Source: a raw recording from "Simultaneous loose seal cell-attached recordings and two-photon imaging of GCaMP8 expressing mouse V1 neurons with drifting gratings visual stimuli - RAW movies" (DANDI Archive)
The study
The authors test jGCaMP8 calcium sensors in layer 2/3 of mouse primary visual cortex, combining imaging with loose-seal, cell-attached recording of one neuron's action potentials, to ask how quickly and reliably fluorescence reports spikes.

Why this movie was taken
It is one of many such recordings, not chosen for its content. A lightly anaesthetised male mouse expresses jGCaMP8f (AAV, synapsin promoter; brighter as calcium rises) in cell bodies and neuropil, about 130 µm deep. The pipette-recorded putative pyramidal neuron lies about 44% from the left and 61% from the top of each panel. Top: fluorescence. Bottom: dF/F against each pixel's 25th percentile in this clip, black -10.8% to white +96.1%. Full-field gratings (0.05 cycles/degree, 1 Hz) are shown to the opposite eye: 180° at 1.8-3.8 and 5.8-7.8 s, 90° at 9.8-11.8 s, 360° at 13.8-15.8 and 17.8-19.8 s, 135° at 21.8-23.8 and 25.8-27.8 s, 45° at 29.8-31.8 s. The clip covers 0-32.8 s in 201 frames, each averaging 20 raw frames (122 Hz; about 0.16 s), so faster changes are blurred. Pixels 0.42 µm; lightly smoothed; no motion or bleaching correction.

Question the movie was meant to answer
Which structures, if any, change in fluorescence, when, and how does this relate to the gratings and the recorded neuron's firing?

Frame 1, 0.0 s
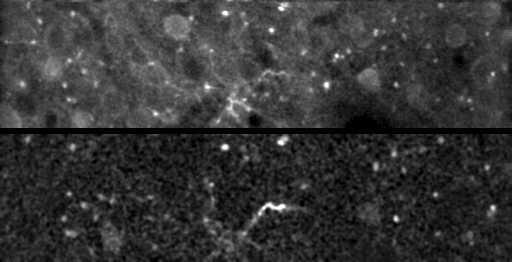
This is layer 2/3 of mouse visual cortex, where pyramidal cells and interneurons sit in a dense felt of dendrites and axons. When a neuron spikes, voltage-gated channels admit calcium; in dendrites, NMDA receptors and local regenerative events can add more without the soma firing. jGCaMP8f binds that calcium and brightens within milliseconds, and extrusion and buffering then dim it. Neurons here are typically tuned to grating orientation or direction, so the stimuli should recruit different subsets, while the pipette supplies one cell's true spike times.

No grating is on yet, and the tissue is mostly quiet: somata, many with dim nuclei because the sensor is largely cytosolic, barely exceed their baseline. A few have sensor-filled interiors, which can reflect strong expression or ill health. The large dark area is probably a blood vessel.

Activity is nevertheless present. One thin, kinked process, probably a dendrite, carries high calcium along its distal stretch, fading toward a branch point near the recorded cell, whose other arms are only faintly raised. That gradient suggests a branch-restricted event. Many scattered bright puncta are probably active boutons. Ownership of the branch is unclear, but the pipette detects no spike here, so back-propagation from the recorded cell does not explain it.

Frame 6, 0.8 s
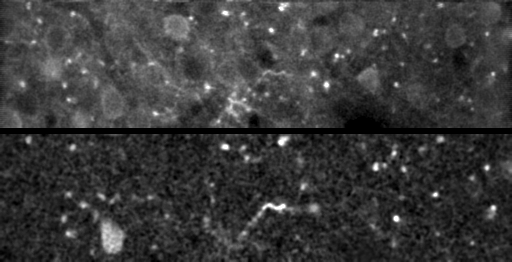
A neuron near the vessel-free, left-hand end of the field, well away from the recorded cell, has probably fired a brief burst spontaneously, since no grating is on yet. Its soma goes from near baseline at 0.3 s to strongly raised calcium at 0.5 s, peaks at 0.7 s, and has lost about a third of the rise by 0.8 s. This fits spike-driven calcium entry followed by buffering and extrusion, but spike number cannot be read from it. The rim brightens first and the interior fills in by 0.7 s, perhaps because calcium reaches the nuclear region later. The stub of a dendrite rises with the soma, as expected if spikes back-propagate.

Neighbouring somata and the recorded cell show no matching rise. Dozens of puncta across the field do share a rhythm, however: they dip together at 0.3 s and then climb together through 0.8 s, while nothing dims in exchange. They are probably boutons of one widely branched axon, or of a few axons firing together, from cells not visibly active here. Their dip precedes the soma's burst and their climb outlasts it, so they are probably not its own boutons.

The kinked branch stays raised throughout, too long for one spike reported by this fast sensor. Sustained or repeated local entry is likelier. A punctum just beyond its tip brightens at 0.8 s; whether they are connected is unclear.

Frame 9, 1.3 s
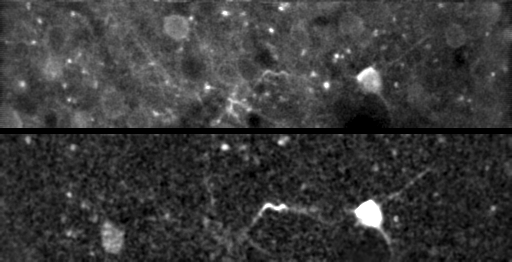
A second neuron, beside the vessel, has probably begun a strong spontaneous burst, since no grating is on. Its soma is near baseline at 1.0 s, moderately raised at 1.1 s, with its rim ahead of its interior, and past the top of the dF/F scale by 1.3 s. Continued growth across two frames suggests several spikes rather than one. By 1.3 s its dendrites have brightened too, one running away from the vessel and one curving along its wall, consistent with back-propagating spikes.

The left-hand neuron rises again at 1.0 s, then decays, so it probably fired a second burst. The recorded cell shows no clear rise.

A faint track now links the kinked branch's far end toward the active soma. The branch may therefore belong to this neuron, although its calcium was high before the soma's rose, and crossing processes remain possible. The punctum beyond its tip had faded by 1.0 s. The widespread puncta peak at about 1.0 s and roughly halve together by 1.3 s, as boutons would if their shared axon, or axons, slowed or stopped firing.

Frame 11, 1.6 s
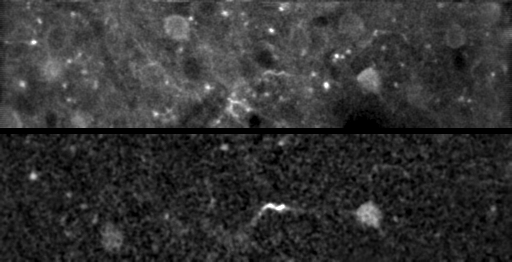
The vessel-side neuron has stopped bursting, or nearly so, and is clearing its calcium. Its soma drops from beyond the dF/F scale at 1.3 s to a high level at 1.5 s and a moderate one at 1.6 s. Its dendrites are almost back to baseline by 1.5 s, well ahead of the soma, as expected when thin processes have more pump-bearing membrane per unit volume. The left-hand neuron also keeps decaying. The recorded cell shows no clear rise, and no grating is on yet.

The faint track toward the vessel-side soma fades along with that neuron's dendrites, so it may belong to this cell. The kinked stretch stays high, which weakens the idea that this burst drives it and favours a separate, sustained calcium source or a focus offset.

At 1.6 s a thin arched neurite beyond the vessel-side soma and a punctum at the far left brighten. Local activity could explain both, but so could a small focus shift.

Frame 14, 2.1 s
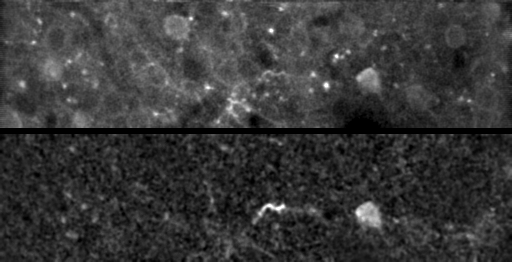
The vessel-side neuron has probably started firing again, soon after the 180° grating came on at 1.8 s. Its soma was still clearing calcium at 1.8 s, turned up slightly at 2.0 s and is clearly higher at 2.1 s. That timing suits a visual response, but this cell also burst without a stimulus, so one presentation cannot separate drive from chance. Its dendrites light up less clearly than in the first burst, so this may be fewer spikes.

It is not alone. Beyond the vessel, a second soma, the area around a third at the right-hand end of the field, and the neuropil between them rise weakly in the same frame, 0.3 s after onset. A shared onset drive to this group is the simplest reading, although it too rests on one presentation. Brighter reference structures keep their intensity, so a depth shift is unlikely to be the cause.

The left-hand neuron has almost returned to baseline and is not recruited. The recorded cell shows no clear rise either.

The kinked branch remains raised across grating onset, with the faint track beyond it visible again, so its signal is still not tied to the stimulus. The arched neurite and far-left punctum have faded, as brief events would.

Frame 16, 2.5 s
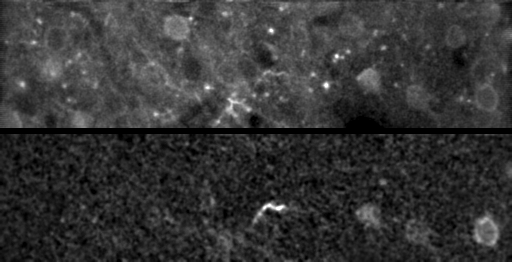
A neuron at the far right-hand end of the field, beyond the vessel, has probably fired a burst during the first cycle of the 180° grating. Its area was weakly raised from 2.1 s, 0.3 s after onset, and its soma is strongly raised at 2.5 s, with a bright cytoplasmic rim around a dimmer, probably nuclear, interior. Other ring-shaped somata do not brighten with it, so a focus shift is unlikely. A cell between it and the vessel-side neuron follows the same course, weakly raised from 2.1 s and higher at 2.5 s, so it is probably firing too.

The vessel-side neuron was already decaying at 2.3 s and falls further by 2.5 s, so its renewed firing was brief. The three neighbours thus begin to rise together after onset, but the two farther ones build for longer. They may prefer different phases of the 1 Hz drift, though chance bursting remains possible after one presentation.

The weak neuropil rise fades, so it gives no sign of sustained drive. The recorded cell stays flat. The kinked branch remains raised while the vessel-side soma declines, again separating the two.

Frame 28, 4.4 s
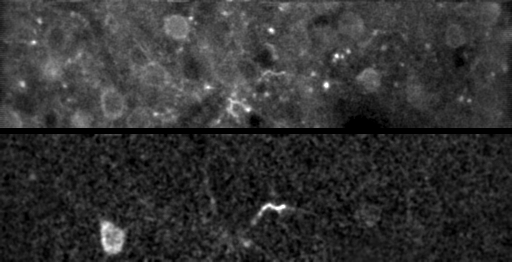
The left-hand neuron that burst before the grating has fired at least two separate bursts around the end of the 180° stimulus. Its soma rises modestly at 2.8-3.0 s, is strongly raised at 3.8 s as the grating ends, falls almost to baseline by 4.3 s and is higher still at 4.4 s, about 0.6 s after offset. The near-complete fall between the peaks points to two calcium entries rather than one slow decay. An offset or rebound response is possible, but earlier spontaneous bursting makes chance just as plausible.

The two neurons beyond the vessel peak at 2.5-2.6 s and then part ways. The right-hand end neuron drops sharply by 2.8 s and is near baseline by 3.4 s. The middle one also decays, then rises modestly again at 3.4-3.6 s, close to one drift period after its first peak. One-per-cycle firing to the 1 Hz drift is therefore possible in that cell, though two peaks are too few to show it. The vessel-side neuron subsides.

Brief puncta beyond the kinked branch's tip at 3.8 and 4.1 s are probably local bouton or neurite activity. The branch itself stays raised past offset, and the recorded soma shows no clear rise.

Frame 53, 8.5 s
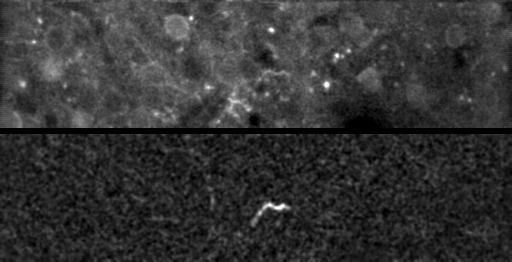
The left-hand neuron keeps firing in small bursts, and the second 180° grating (5.8-7.8 s) brings only weak activity elsewhere. Its soma falls from its 4.4 s peak to a modest level by 4.9 s, climbs again to a clear peak at 5.4-5.6 s, just before onset, and shows small further rises at 6.4 and 7.5 s before reaching baseline by 8.5 s. Repeated calcium entry, rather than one slow tail, therefore keeps it raised. Because this pattern begins before the grating, it looks largely spontaneous.

The right-hand end neuron active at 2.5 s has a faint rise at 6.4 s, rises again from 7.5 s, before offset, and peaks at 7.9 s, then clears by about 9 s. Its repeated activity makes drive by 180° more plausible. Its main peak comes late in this presentation but early in the first, so phase-locking still lacks support. The vessel-side neuron does not repeat its earlier onset response, nor does the cell between them clearly do so.

Small puncta and short neurite segments, including some below the kinked branch at 6.6 and 7.9 s, light up briefly, suggesting local activity. The branch stays raised before, during and after the grating, while the recorded soma remains flat.

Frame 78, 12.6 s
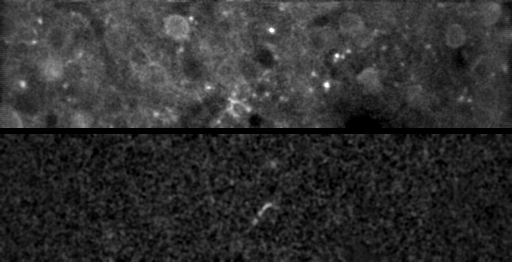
The kinked branch is losing its sustained signal for the first time, and it does so from its far tip inward. The tip fades from about 11 to 12 s, the kink falls through 12.3-12.8 s, and at 12.6 s only the part toward the recorded cell stays clearly raised. A retreat over roughly 20 µm in about two seconds suits local calcium entry ending first at the tip, followed by clearance. Bright structures nearby keep their intensity, so a whole-field focus change is unlikely, though a small movement of this one process cannot be excluded. The fading begins before the 90° grating ends at 11.8 s.

The left-hand burster rises from 9.3 s and peaks at 9.7 s, before the grating comes on at 9.8 s, so this burst was probably spontaneous. It stays high to 10.0 s and decays by 10.7 s.

Soon after onset, other cells join in weakly. At 10.2 s, 0.4 s into the grating, an upper right-hand soma flares and the right-hand end neuron rises a little. A soma to the left of the recorded cell then builds to a peak at 10.8 s and stays raised to about 11.3 s. Drive by 90° is possible, but it is shown only once.

Isolated puncta flash during and after the grating, probably brief bouton or spine activity. The recorded soma stays flat.

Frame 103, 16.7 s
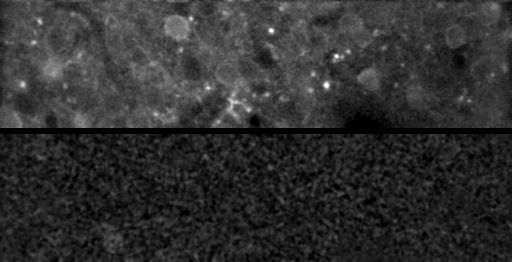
The left-hand neuron fires again around the end of the 360° grating, after two smaller bursts before it. Its soma is weakly raised at 13.1 and 13.6 s, before onset at 13.8 s, nearly back to baseline from 14.4 to 15.9 s, moderately raised at 16.1 s (0.3 s after offset), highest at 16.4 s, and fading by 16.7 s as calcium is cleared. The stronger calcium at its rim fits cytoplasmic sensor around a dimmer nucleus. An offset response is possible, and the cell is notably quiet while the grating is on, but its earlier rises show that it also fires unprompted.

The kinked branch is back at baseline by about 13.4 s, before the grating, and does not recover; its last stretch to fade is the one nearest the recorded cell. Its calcium entry has probably ended, since neighbouring structures persist. A fainter, upright neurite beside the recorded cell, also raised until now, falls to baseline at about 15.7 s. The two declines are about three seconds apart, so one abrupt focus change did not cause both.

A bright punctum above the branch flares at 13.9 s, and the tip of a branched process below the recorded cell at 16.1 s, both probably local activity. The recorded soma and neuropil show no clear rise.

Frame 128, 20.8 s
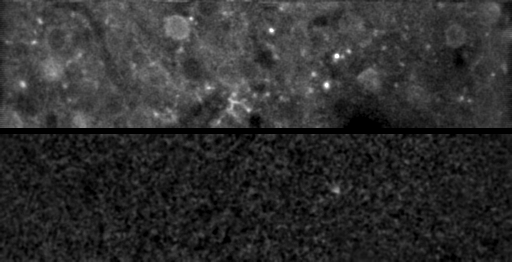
The left-hand neuron fires before the second 360° grating, falls silent during it, and fires again about 0.7 s after it ends. Its soma rises from 16.7 s to a peak at 17.0 s, decays through 17.4 s and is at baseline by 18.0 s. It then stays flat until a new rise at 20.5 s, strongest along its rim and mostly cleared by 20.8 s. The burst after the first 360° grating peaked at a similar delay, so an offset response, or release from suppression by the grating, gains some support. The rise at 17.0 s came without any such cue, however, and two repeats cannot exclude chance.

The other visible somata stay quiet throughout the grating.

Small structures flash singly: a far-left punctum at 17.4 s, a pair at the right-hand end around 18.5-18.7 s, and one in the bright cluster above the vessel at 18.9 s and another at 20.8 s. These are probably bouton or neurite events. A lower part of the branched process below the recorded cell flares at 19.3 s, while the recorded soma stays flat, and the kinked branch remains at baseline.

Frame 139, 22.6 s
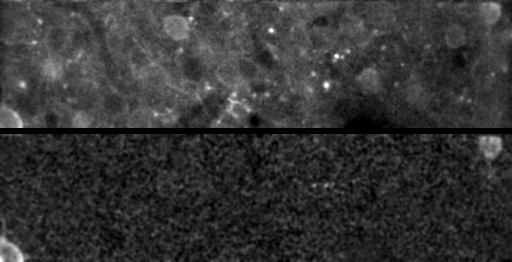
Two neurons at opposite ends of the field have probably burst almost together, about 0.8 s into the 135° grating. One soma sits at the lower left-hand edge, the other at the upper right-hand edge. Both are at baseline at 22.3 s and strongly raised at 22.6 s, so their calcium entered within about 0.3 s. The left-hand cell has the stronger rim, with a dimmer, probably nuclear, interior, and a process leaving its soma rises with it. The right-hand soma fills more evenly, with only a faint process below. Most other somata stay flat, so a focus shift is an unlikely cause.

Shared tuning to 135°, or to a phase of its drift, could explain the pairing, but so could chance. The repeat at 25.8 s will be a better test.

Two neighbouring puncta above the vessel, raised weakly from 22.0 to 22.6 s, may be boutons driven by the grating. Puncta seen before onset were single flashes. The recorded soma shows no clear rise.

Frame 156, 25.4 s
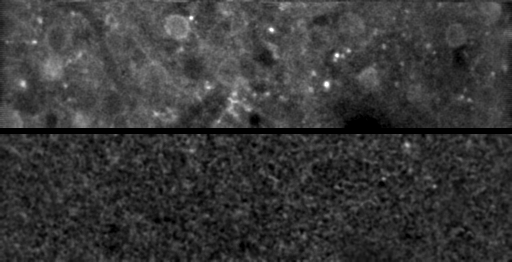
The two neurons that burst together during the 135° grating have stopped firing, or nearly so, and are clearing their calcium. The right-hand cell peaks a frame later than the left, at 22.8 s. By 23.1 s, both somata have lost half or more of their signal. By 23.6 s the right-hand cell is close to baseline, while the left keeps a weak residue that fades over the next second. That course suits a short burst followed by buffering and extrusion. Neither cell shows a new rise at about 23.6 s, one drift cycle after the burst and with the grating still on, so locking to the 1 Hz drift gains no support.

The paired puncta above the vessel also fade by 23.1 s, so any grating drive of them was not sustained. A small patch below and beside the recorded cell flares at 23.9 s, just after offset, probably local neurite activity. Three puncta beyond the vessel at 25.4 s precede the next grating, so they are not responses to it; slight movement may contribute. The recorded soma and kinked branch stay flat.

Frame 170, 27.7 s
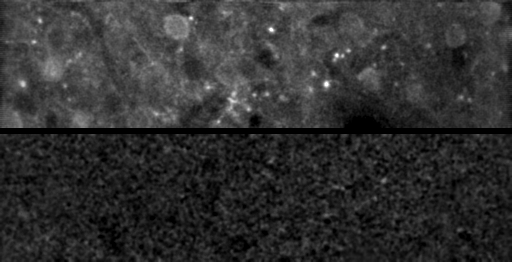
Calcium rises sharply in a soma-like structure overlapping the recorded cell at 26.7 s, 0.9 s into the second 135° grating. It climbs within one frame, falls to about a quarter by 26.9 s and is gone soon after. The patch is about 10-12 µm across and dim in its middle, like a small soma. It covers only the lower part of the recorded cell's ring and extends some 5 µm beyond it, and it is brightest where the branched process below begins. The upper part of the ring does not rise. The pipette detects no spike at this time. A neighbouring neuron or its dendrite, partly overlapping the recorded one, is therefore the likeliest source. A spike missed by the pipette is possible but less likely, because several spikes should have filled the whole ring. The grating may have driven it, but this is its only such event so far.

The paired burst of the first 135° presentation does not repeat: both neurons stay near baseline at 26.6 s, at the same delay. Shared drive by 135° therefore loses support, although cortical responses vary between trials.

Calcium otherwise rises in isolated puncta, one at the far left at 25.7 s, just before onset, and one near the vessel at 26.9 s. Paired light and dark edges in the cluster above the vessel suggest slight sideways movement of the tissue. The kinked branch stays at baseline.

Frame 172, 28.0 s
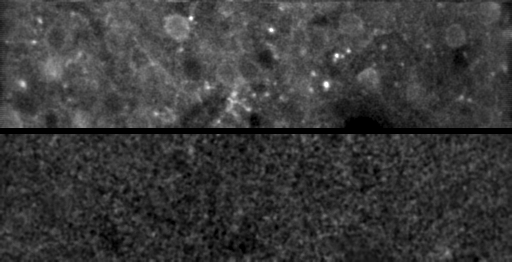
The visible network stays quiet as the second 135° grating ends at 27.8 s. No soma shows a clear calcium rise by 28.0 s, 0.2 s after offset, so there is no sign yet of a fast offset response, though a later one remains possible. The two neurons that burst during the first 135° presentation are still near baseline, so the whole repeat passes without a clear second paired burst, which further favours chance or trial-to-trial variability over reliable drive.

A faint streak by the vessel-side soma at 27.9 s is close to noise, so neither weak neurite activity nor slight movement can be excluded. A small, weak patch beyond the vessel at 28.0 s could be the start of local neurite or cell activity, but one frame cannot establish that. The soma-like patch that flared over the recorded cell at 26.7 s has fully cleared and does not return, and the kinked branch stays flat.

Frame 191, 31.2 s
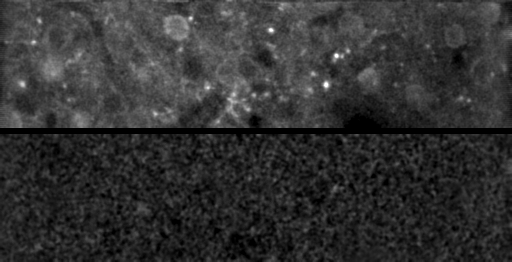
A soma cut off by the far left-hand edge fires early in the 45° grating (29.8-31.8 s). It is strongly raised at 30.0 s, 0.2 s after onset, with a bright rim, is already lower at 30.2 s and near baseline by about 30.8 s, which fits a short burst followed by clearance. A trace of it appears at 29.8 s, so calcium entry began around onset, possibly too early for visual drive. A patch cut off by the right-hand edge rises at 30.3-30.7 s, and a soma to the left of the recorded cell rises modestly at 30.8 s. Grating drive is possible, but a single presentation cannot show it.

Activity also occurs without a stimulus. From 28.9 to 29.8 s, before onset, scattered puncta across the field rise weakly together, many at sites active together in the first two seconds. They are probably boutons of the same axon or axons firing again. A beaded neurite beside the vessel-side soma is active from 28.4 to 29.5 s, while that soma stays flat, so its signal is local or belongs to another cell. A far-left punctum flares strongly at 29.0 s and is gone by 29.5 s.

The weak patch seen at 28.0 s was no sustained offset response. The recorded soma and kinked branch stay flat.

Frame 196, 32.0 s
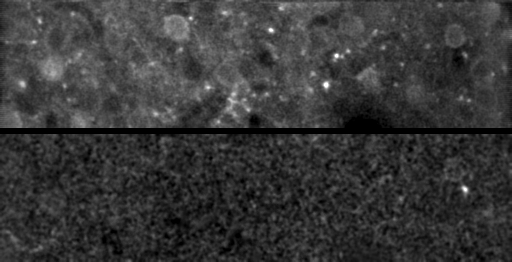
As the 45° grating ends at 31.8 s, calcium rises in individual small structures, probably boutons or spines, without clear recruitment of whole neurons. A punctum in the cluster above the vessel flares at 31.3 s, falls to a trace by 31.5 s, flares more strongly at 31.7 s and is gone by 31.8 s, which suggests two brief calcium entries with fast clearance between them. Another beyond the vessel flares only at 31.8 s. A third, near the right-hand end, is faintly raised at 31.3 s and strongly raised at 32.0 s. Their different timing argues against one shared axon or a common offset response, and the first flares precede offset.

A thin, curved neurite at the lower left is weakly raised at 31.8 and 32.0 s, perhaps from a modest event along one branch. At 32.0 s a right-hand soma shows a faint ring, the sensor-filled left-hand soma edges up and scattered puncta begin a faint common rise. Each change is close to noise, so it is too early to call this network activity. The recorded soma shows no clear rise, and the kinked branch stays flat.

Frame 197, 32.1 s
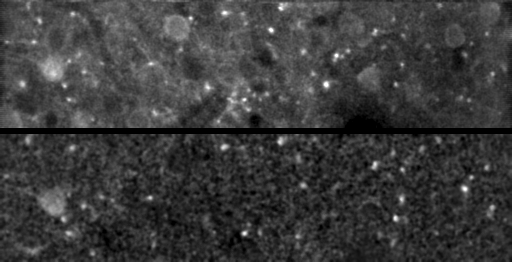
A widespread set of boutons has probably fired together, 0.3 s after the 45° grating ended. Between 32.0 and 32.1 s, about three dozen puncta rise at once across the whole field, with little rise in the surrounding neuropil. Most sit exactly where puncta were active together in the first two seconds of the clip, so this is probably the same axon, or the same few axons, firing again. A branching interneuron axon or a widely spread long-range input could supply so many sites; the parent soma cannot be identified here. A shift in depth is unlikely: almost no structure dims in exchange, and the bright cells, dark nuclei and stable puncta keep their contrast. An offset response is possible, but the same set was active before any grating.

The sensor-filled left-hand soma rises moderately and evenly, including its interior, so it has probably begun to fire as well.

The right-hand punctum already active at 32.0 s is dimmer, consistent with calcium clearance. The recorded soma shows no calcium rise, and the pipette detects no spike.

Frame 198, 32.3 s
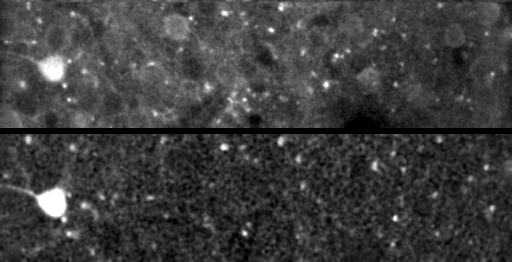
The sensor-filled left-hand neuron has fired a strong burst, probably of several spikes, about half a second after the 45° grating ended. Its soma climbs from moderately raised calcium at 32.1 s to past the top of the dF/F scale. A dendrite leaving it toward the edge of the field lights up along its visible length, as expected if spikes back-propagate. The response also shows that a filled interior does not mean this cell is silent. An offset response is possible, but spontaneous bursting elsewhere in the movie makes chance equally plausible.

Neighbouring somata do not clearly join in. The scattered boutons stay raised in the same places, so their axon or axons have kept firing for at least two frames. They overlap this burst, but they are probably not this cell's own boutons: the same set was active in the first second, when this soma was at baseline. A shared input or brain state could excite both. A few right-hand puncta and the curved lower-left neurite dim, as calcium is cleared. The recorded soma shows no clear rise.

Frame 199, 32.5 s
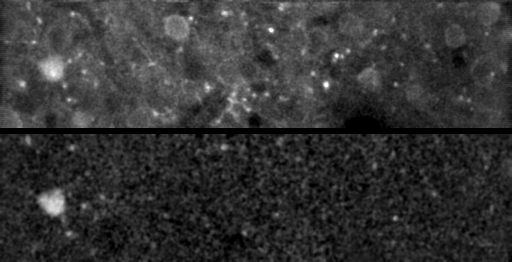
The sensor-filled left-hand neuron has stopped firing, or nearly so, and is clearing its calcium. Its soma falls from beyond the dF/F scale to a high level within that range, so the true size of the drop is unknown. Its dendrite, bright at 32.3 s, is back to baseline. Faster clearance is expected in a thin process, with more pump-bearing membrane per unit volume.

The widespread boutons dim together, losing well over half their signal in one frame while keeping a weak residue. A common fall at fixed sites suits the end of shared axonal firing followed by fast clearance, as after their earlier episode. Their episode has lasted only a few tenths of a second, much shorter than the one at the start of the clip. Cell bodies and stable puncta look unchanged across it, so the tissue has not visibly moved in depth. The recorded soma shows no rise.

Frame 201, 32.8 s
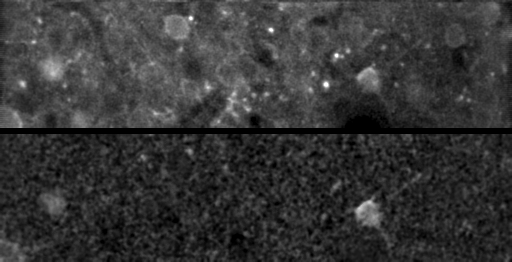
The vessel-side neuron has probably fired a new burst about 1 s after the 45° grating ended. Its soma is at baseline at 32.6 s and strongly raised at 32.8 s, with calcium signal highest along part of its rim. Two dendrites rise with it, one leading away from the vessel and one along its wall, as in the burst at 1.3 s, so back-propagating spikes are again likely. The kinked branch stays flat, which gives no support to its belonging to this cell, though it may now be out of focus.

A soma at the lower left-hand edge, probably one of the pair active at 22.6 s, also rises moderately with a faint process, so its firing is not confined to 135°. The sensor-filled left-hand neuron keeps clearing calcium and is only weakly raised. With no grating on, these rises suit spontaneous firing, although a late offset effect cannot be excluded. The recorded soma shows no clear rise as the clip ends.

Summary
In layer 2/3, spikes and local dendritic or synaptic events admit calcium, jGCaMP8f brightens, and buffering and extrusion dim it again. Here activity was sparse: single neurons burst and mostly cleared their calcium within about a second. One left-hand neuron was the most active, bursting from 0.5 s to 20.5 s at irregular intervals, often with no grating on. The vessel-side neuron burst at 1.3 s, before any grating, again at 2.1 s and at 32.8 s; its dendrites rose with its soma, as expected if spikes back-propagate. Two neurons beyond the vessel fired at 2.5-2.6 s, and one of them again at 7.9 s. Two distant neurons rose together at 22.6 s during 135°, without a visible repeat. A kinked neurite stayed raised until about 12 s, then fell to baseline from its tip inward. A soma-like patch overlapping the recorded cell flared at 26.7 s. Dozens of boutons scattered across the field rose and fell together at 0-2 s, weakly near 29 s, and at 32.1-32.3 s, when a sensor-filled neuron also burst.

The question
Partly. Somata, some attached dendrites, a long-active neurite, isolated puncta and a co-active set of boutons changed. Their relation to gratings remains unproven. Candidates are three neighbours that rose 0.3 s after the first 180° onset, of which one was clearly active again, and late, in the second; weak rises in several cells after 90° onset; and the left-hand neuron, which peaked about 0.6-0.7 s after both 360° gratings. Each is weakened by firing without stimuli or by failure to repeat, and with one or two presentations per direction, tuning cannot be judged.

The pipette detected no action potentials in this clip, and the recorded cell's ring gave no whole-soma response, so fluorescence and spikes agree that it was silent. The flare at 26.7 s covered only the lower part of its ring and extended below it, so it most likely came from an overlapping neighbour. The clip therefore cannot show how fluorescence follows this cell's spikes.

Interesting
1. About three dozen puncta shared one time course at fixed sites, while almost nothing dimmed, so they are probably boutons of one branching axon or a few synchronous ones. The vessel-side neuron's strong bursts came only during or just after their two main episodes, which hints at shared drive or brain state. Confidence is fairly high for co-activity, low for the link. Faster volumetric imaging could trace the axon.

2. The kinked neurite stayed raised for about 12 s, across gratings and independently of the vessel-side soma. Dendritic plateaus typically last hundreds of milliseconds (PMC4132263), so one plateau would not suffice. Stable neighbours weaken a whole-field focus shift, but movement of this process remains possible. Confidence is low; a calcium-insensitive red fill would test it.

3. A soma-sized signal overlapped a silent recorded cell. An image region drawn around that cell would have reported false spikes. Confidence is moderate; imaging at several depths would separate the two.

4. The sensor-filled neuron still burst strongly. Filled interiors can mark ill health, but filled cells expressing jGCaMP8s also respond normally (PMC10062490). Confidence is fairly high for activity, low for health.

